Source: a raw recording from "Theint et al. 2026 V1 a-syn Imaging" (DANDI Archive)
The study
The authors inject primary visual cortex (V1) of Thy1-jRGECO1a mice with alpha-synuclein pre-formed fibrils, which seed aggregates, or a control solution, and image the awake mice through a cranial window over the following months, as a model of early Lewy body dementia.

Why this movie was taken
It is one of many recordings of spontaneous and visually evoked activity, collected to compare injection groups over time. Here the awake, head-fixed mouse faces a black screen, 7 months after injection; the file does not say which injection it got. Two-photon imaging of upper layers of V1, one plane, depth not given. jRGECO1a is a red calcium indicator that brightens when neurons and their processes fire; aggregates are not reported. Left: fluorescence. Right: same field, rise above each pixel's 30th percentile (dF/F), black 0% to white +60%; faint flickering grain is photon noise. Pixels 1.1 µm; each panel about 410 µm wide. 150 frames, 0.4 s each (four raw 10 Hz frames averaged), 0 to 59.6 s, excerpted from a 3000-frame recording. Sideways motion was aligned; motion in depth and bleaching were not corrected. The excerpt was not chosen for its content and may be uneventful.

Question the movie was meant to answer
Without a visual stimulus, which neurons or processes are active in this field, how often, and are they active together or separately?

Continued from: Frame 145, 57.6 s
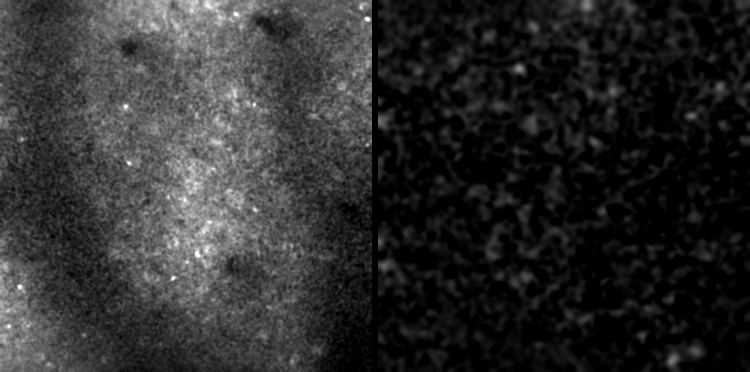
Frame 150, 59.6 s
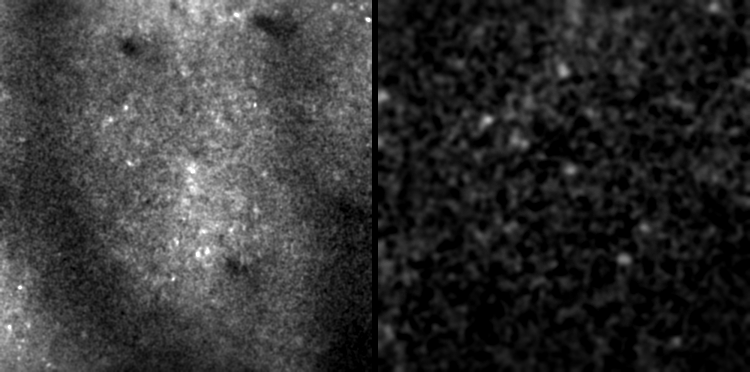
The network ends the excerpt as it began, with a few neurons firing in staggered, overlapping bursts. A probable soma near a lateral field edge, the one that fired at 29 to 34 s and at 50.4 s, appears at 58.4 s, reaches its peak at 58.8 s, stays raised at 59.2 s and is gone by 59.6 s. It also brightens in the fluorescence while its surroundings stay low, which supports its own spiking. A central cell about 210 µm away peaks at 59.2 s and is weaker at 59.6 s, as expected for calcium clearance; the two overlap but start at different times.

At 58.0 s a row of spots spans about 70 µm beside the upper vascular spot, possibly an active dendrite or several cells. Most of it vanishes within one frame, which this fast indicator allows, though refocusing is not excluded.

By 59.6 s different weak sources and faint upper neuropil remain. Over this minute, activity was sparse and mostly separate, but several neurons returned repeatedly and activity bunched in time slightly more than chance. No assembly clearly repeated, and uncorrected depth motion still limits how firmly single coincidences can be judged.

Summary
Thy1-driven jRGECO1a reports mainly pyramidal neurons (PMC6181368): spikes admit calcium, the indicator brightens, and clearance dims it, with a half-decay of 0.11 to 0.18 s in those mice. A cell that stops spiking can therefore vanish within one 0.4 s frame, and longer signals mean continued spiking. Without patterned input, recurrent drive and arousal probably decide which cells fire, though behaviour is not recorded here and excitatory V1 cells are largely unresponsive to locomotion in darkness (PMC5030095).

Here a few cells were active at a time. One soma in the central cluster was bright at 0.0 s, and probably again at 6.8 s. Looser coincidences came at 18.4 to 18.8, 27.2, 29.2 and 33.6 s. Neuropil rose almost field-wide at 50.0, 53.6 and 56.4 s. One lower-edge neuron stayed active from about 50.8 to 54.4 s, apart from a dip, and burst most strongly at 56.4 to 57.2 s. Staggered firing continued to 59.6 s.

Neuropil fell by about 9 to 10% at 14.4, 34.4 and 52.4 s, with smaller dips at 26.4, 30.4, 31.6 and 48.4 to 48.8 s. Puncta stayed sharp and in place, so these are probably brief shared lulls rather than smearing, refocusing or laser dimming.

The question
The movie answers this partly. Active sources are scattered probable somata, with a few possible processes. On average two or three stand out at once, and at most about eight. Most transients last one or two frames. Of about 115 sources detected, roughly half are active once and half return; the busiest fire in about seven separate episodes. One minute gives only rough rates.

Firing is mostly separate. The number of active cells varies more than chance shifts of each cell's timing predict, so there is modest shared modulation, and it rises and falls with the neuropil. The largest coincidences, at 18.4, 27.2 and 50.0 s, are no bigger than chance can produce, and no group clearly repeated. Movement matters most at 27.2 s and 46.4 to 47.6 s, when puncta lose contrast. The recording alone cannot show any effect of alpha-synuclein.

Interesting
1. The neuropil lulls last about 0.4 to 0.8 s and few cells are active in them. Similar dips with sharp puncta occur in two other recordings of this mouse. Neuropil in V1 is known to be coherent over at least 200 µm (PMC5519560), so a short withdrawal of shared input is plausible. Confidence is moderate; a small depth change or optical cause is not excluded. Simultaneous field potentials, pupil and running records and a static green marker would test it.

2. Neurons return with different companions: one near a lateral edge fires around 29, 31, 33, 50 and 59 s, and its strong partners of 29.2 s are not those of 33.6 s. Neighbours 14 to 50 µm apart are active together about as often as chance, so apparent turn-taking does not require local inhibition. Cells may join flexible groups. Confidence is low to moderate; correlations across all 3000 frames, excluding motion, would help.

3. Several puncta persist from 0.0 to 59.6 s with little dF/F change. jRGECO1a is known to accumulate in lysosomes, as puncta positive for LAMP-1 (PMC4846379), including in Thy1 lines (PMC6181368). That is the likeliest identity, though lipofuscin may add to it. Confidence that they are not firing somata is fairly high. Emission spectra, indicator-free littermates, and LAMP1 and phospho-synuclein staining could identify them.

